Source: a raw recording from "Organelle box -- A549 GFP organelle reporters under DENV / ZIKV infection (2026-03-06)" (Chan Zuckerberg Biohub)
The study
Live A549 human lung adenocarcinoma cells, each well carrying one GFP-tagged organelle marker, were imaged in 3D every 6 h on a spinning-disk confocal in two uninfected wells, one Dengue-infected well and one Zika-infected well. With this marker there are 17 uninfected, 9 Dengue and 9 Zika fields. The collection allows organelle reporters to be compared across these conditions.

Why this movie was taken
It is one uninfected control field, from well A3; nobody chose it for what it shows, and it may be uneventful. Left: GFP-tagged VPS35, a marker for retromer / endosomes, as a maximum projection that may not span the full cell depth, reduced in size and shown at gamma 0.7 with fixed contrast; the brightest parts can saturate. Right: label-free phase of the same field, one plane, reconstructed from brightfield. Scale 0.353 µm per pixel. Only 4 frames, at 0, 6, 12 and 18 h after the first; cells can move, divide or detach unseen between them. Virus dose and the exact delay before filming are not given. No nuclear, membrane or infection channel is shown, and bleaching, drift and focus are not corrected.

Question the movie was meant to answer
Without virus, what do the VPS35 signal and the cells' shape, number and position look like over 18 h, as a baseline for the infected wells?

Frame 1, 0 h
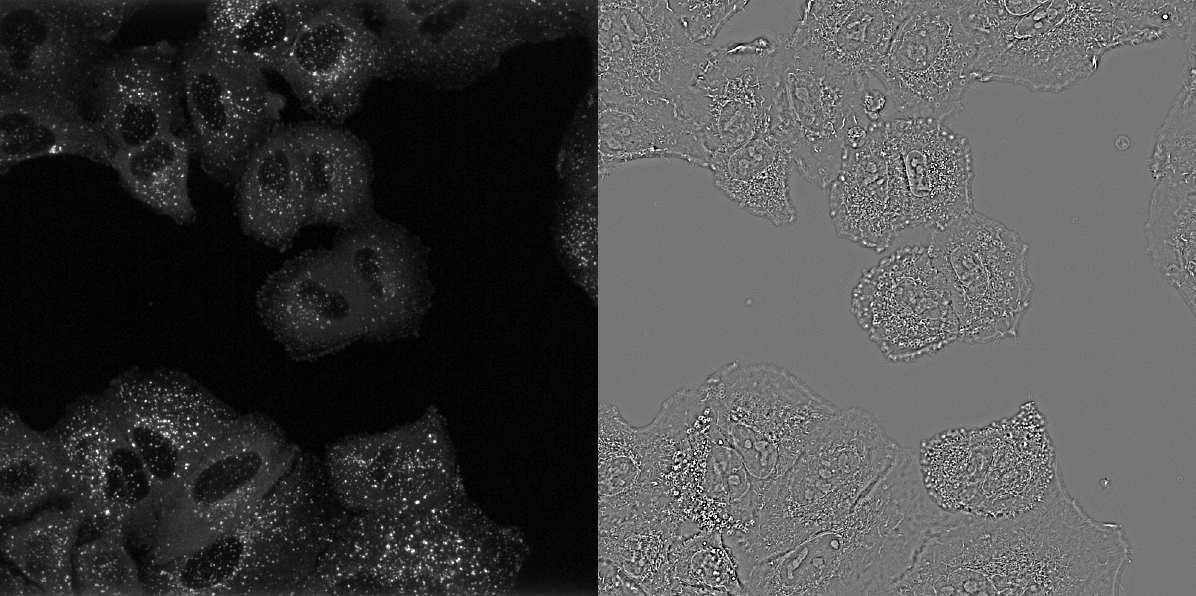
These A549 cells are sorting cargo through endosomes, and tagged VPS35 shows where one part of that machinery sits. VPS35 is the scaffold of retromer, which it forms with VPS26 and VPS29. From other work, retromer cycles between cytosol and endosomal membrane, recruited largely by Rab7 and SNX3, and helps send receptors and transporters back to the Golgi or plasma membrane instead of to lysosomes [PMC6031384]. Dengue and Zika viruses enter by endocytosis [PMC2592694, PMC7069030], so this uninfected well shows how much the compartment and the cells vary without virus.

At the start, VPS35 marks many separate puncta, probably retromer-bearing endosomes, over a faint cytoplasmic haze that fits a soluble pool. Nuclei largely exclude it; dots across them probably lie above or below in the projection. Cells already differ: of the two central pairs, the lower carries sparse, small puncta, about 5 per 100 µm², while the cells at the lower right hold about 11, many of them brighter and some enlarged. Reporter level, cell thickness or endosome load could each explain this.

The cells are attached and grow as epithelial islands with open substrate between them. Some border cells extend thin, flat margins into that space, while others are compact and granular. The granular body at the lower right already holds two nuclear outlines in phase, so it is two tightly joined cells or one binucleate cell. Closely paired cells may be recent sisters, but no division is visible. There is room to spread, migrate and divide.

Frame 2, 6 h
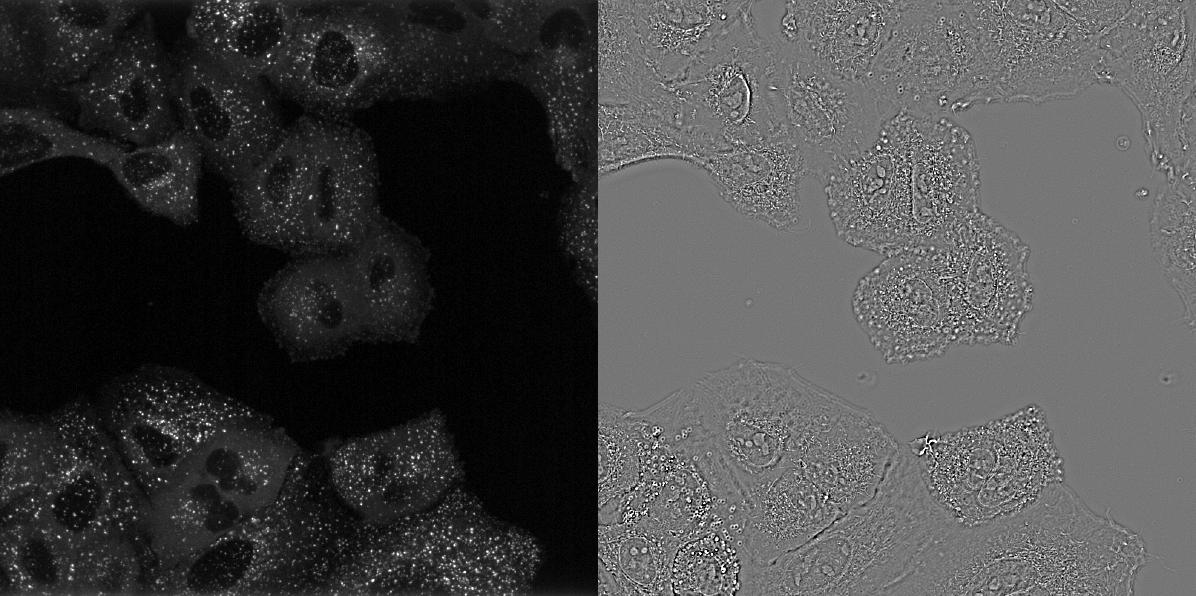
A cell in the lower-left island has probably divided. Where it had one large oval nucleus, about 230 µm² in projection, two lobed nuclei of about 135 µm² each now lie in the same puncta-poor cytoplasm. Two nuclei of roughly half the area fit freshly reformed daughter nuclei; mitosis went unseen, so a binucleate cell or an arriving neighbour remains possible. Each nucleus has its own cluster of VPS35 puncta beside it, as expected if each daughter received a share of the endosomes.

The islands are also closing gaps by spreading and migrating. A VPS35-positive cell now fills the open corner between the upper island and the cells at the right border, which a thin margin at the field edge may already have linked. It may have come from either group or from outside the field. The upper island's free margin beside it has advanced several micrometres. The upper central pair presses more closely against the lower pair. The smooth concave edge at the left barely moves, as if held in balance between protrusion and tension.

Retromer remains punctate over a soluble haze, with no general clumping or loss. The lower central pair still has sparse puncta, mostly beside or over its nuclei, which favours a cell-to-cell difference lasting hours. Six hours is too long to follow single endosomes.

The granular body at the lower right again shows two nuclei, now clearly outlined.

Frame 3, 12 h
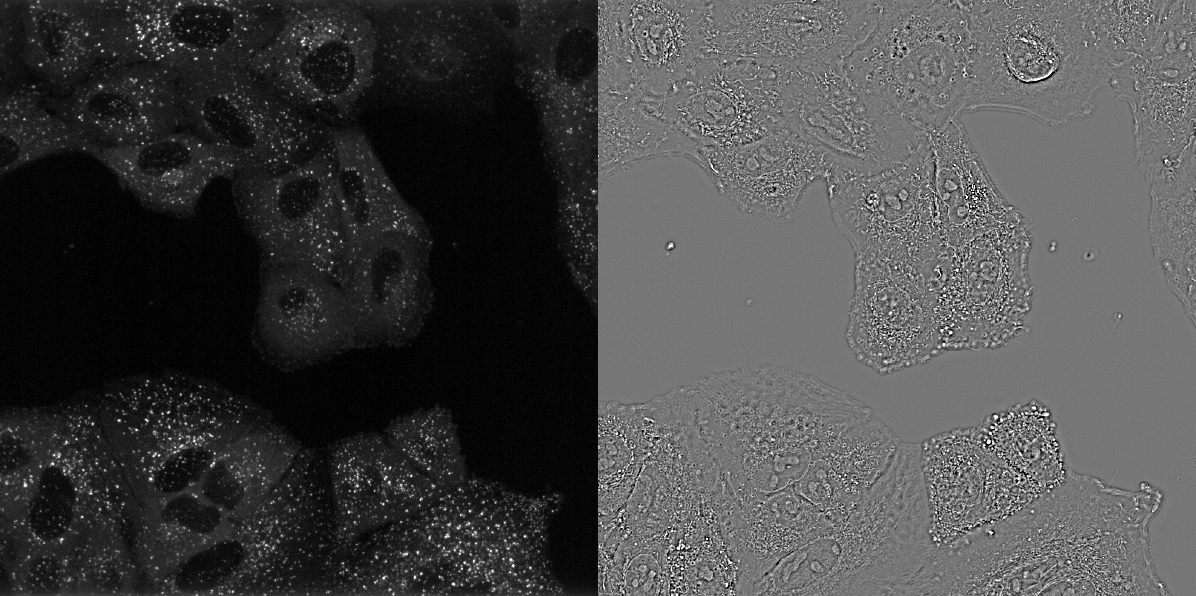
The central pairs have closed the notch between them into one four-cell island. The upper pair's rounded outline has become angular, and its right-hand member has stretched along the free edge toward the upper island. Spreading and stronger cell-cell adhesion, with tension along the border, probably drive this, though neither junctions nor actomyosin is labelled.

In the lower-left island, the two lobed nuclei have become smoother ovals with a thin line between them in phase. This fits daughter nuclei rounding up in early interphase, and strengthens the case for a division before 6 h. Failed cytokinesis would also leave two such nuclei.

The compact granular body at the lower right now shows a clear boundary, with one nucleus on each side. Two nuclei were already outlined in it earlier, so this does not require a new division. Two tightly joined cells, perhaps sisters, have probably drawn apart enough for their border to show.

VPS35 is still punctate over a soluble haze. In the lower-left cell of the central island, the puncta cluster now lies on the other side of the nuclear shadow, mainly because the nucleus shifted about 8 µm in phase while the cluster moved about 5 µm. The endosomes probably stay near the cell centre as the nucleus moves or rotates around them. The upper-right margin keeps advancing into open substrate.

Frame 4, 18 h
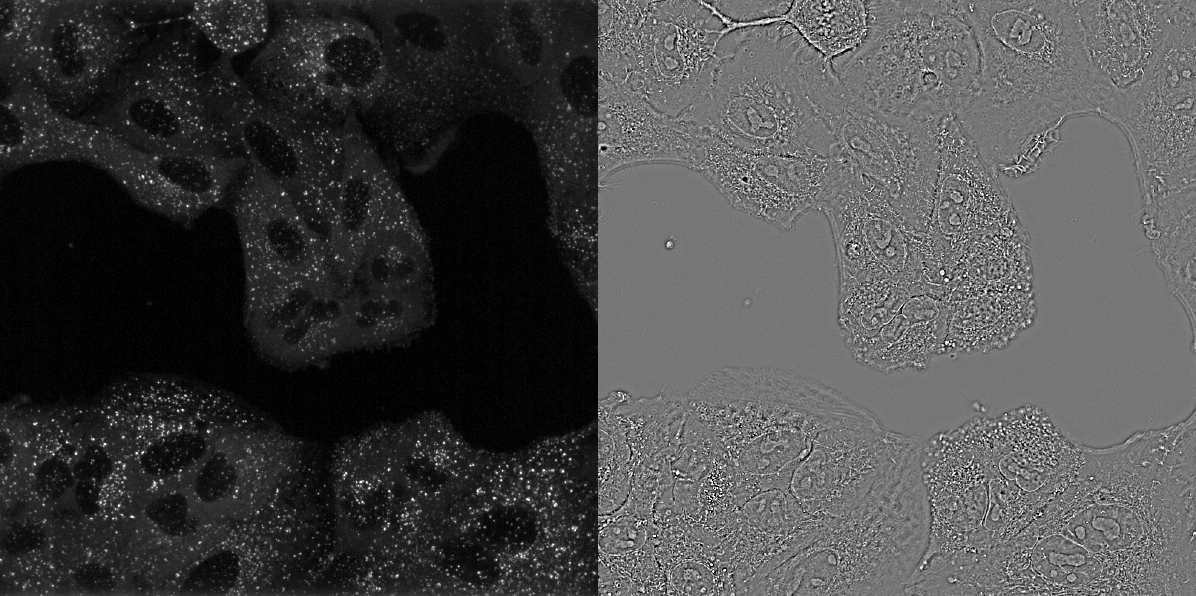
The lower pair of the central island has probably divided. Where each cell had one main nuclear shadow at 12 h, several small, lobed ones now lie within nearly the same footprint, and phase shows a boundary between two nuclei on the left. Multilobed nuclei are an alternative, since mitosis went unseen. The probable daughters keep sparse, small puncta, so low reporter or endosome load may be inherited. At the far left of the lower-left island, one large nucleus of about 270 µm² is likewise replaced by a smaller one and a lobed one with a line between them, another probable division.

A cell from the upper island has moved in between the upper central pair. Its nucleus travels about 18 µm and the pair's nuclei move apart, so the islands exchange neighbours as well as touching. At the upper right, the broad margin has advanced up to about 20 µm and ends in a ruffled ridge, as an active leading edge might.

The granular lower-right cells have flattened, and a third nuclear outline faces the left one across a straight border. One may have divided, or an overlapping neighbour may contribute. The spread neighbour now reaches the right border along a smooth concave edge, probably tensioned by actomyosin.

VPS35 remains punctate. At the top, a flat cell with a clear nucleus at 12 h is replaced by a bright, rounded one with thin fibres and no nuclear shadow, which favours mitotic rounding; partial detachment remains possible. Over 18 h, uninfected cells spread and probably proliferated without field-wide retromer loss.

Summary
These A549 cells keep sorting cargo through endosomes while their epithelial islands spread and probably proliferate. VPS35 is retromer's scaffold. From other work, retromer is recruited to endosomes from the cytosol and returns receptors and transporters to the Golgi or plasma membrane [PMC6031384]. Throughout, tagged VPS35 forms many puncta over a soluble haze, largely outside nuclei.

At 0 h, the islands are separated by open substrate, and cells differ in puncta number and brightness. By 6 h, a lower-left cell has probably divided, and a cell fills the corner between the upper island and the right-hand group. By 12 h, the probable daughters' nuclei have rounded, the central pairs form one four-cell island, and a border shows between the two nuclei that the granular lower-right body held from the start. By 18 h, the lower central pair and a far-left cell have probably divided, an upper-island cell has moved between the upper central pair, and the upper-right margin has advanced with a ruffled edge. Adhesion and actomyosin probably drive the shape changes, but neither is labelled.

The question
The movie answers this partly. Without virus, VPS35 stays punctate at 0, 6, 12 and 18 h, at a steady 7.3 to 7.5 detected puncta per 100 µm² of cell, with no field-wide loss, clumping or shift to a diffuse pool. Some cells gather puncta beside their nuclei at every time, so local clustering alone would not indicate infection. Cells stay mostly attached, and their cover rises from about 62% to 74% of the field; one cell is rounded at 18 h, probably in mitosis. Cell number probably rises, as paired smaller nuclei replacing single large ones suggest, but mitosis was not followed and cells may enter the field. One field, without depth and focus correction, cannot give the normal range or retromer's transport activity.

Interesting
1. The lower central neighbours both appear to divide between 12 and 18 h. They may be sisters with synchronised cycles; chance or multilobed nuclei could also explain this. The lower-left cell's sequence, one nucleus, then two lobed ones, then two smooth ovals, makes recent division the likelier reading. Confidence is moderate for division, low for synchrony. Imaging every 10 min with H2B and FUCCI reporters would test it.

2. Sparse VPS35 puncta persist in these cells and their probable daughters, at 5 to 6 per 100 µm², while the lower-right granular cells carry 10 to 13. Granularity in phase therefore does not predict puncta load. Inherited reporter level or endosome number could explain the difference. I am fairly confident of the difference, less of its inheritance. Lineage tracking with endogenous VPS35 and Rab7 staining would separate these.

3. The lower-left island's free margin carries few VPS35 puncta in its outermost few micrometres at every time, and at 18 h phase shows parallel ripples there most clearly. Actin arcs may support this lamella while endosomes stay nearer the cell body; thinness could also hide puncta. Confidence is moderate for the pattern, low for the cause. Live actin and microtubule imaging, with brief blebbistatin or nocodazole treatment, would test it.

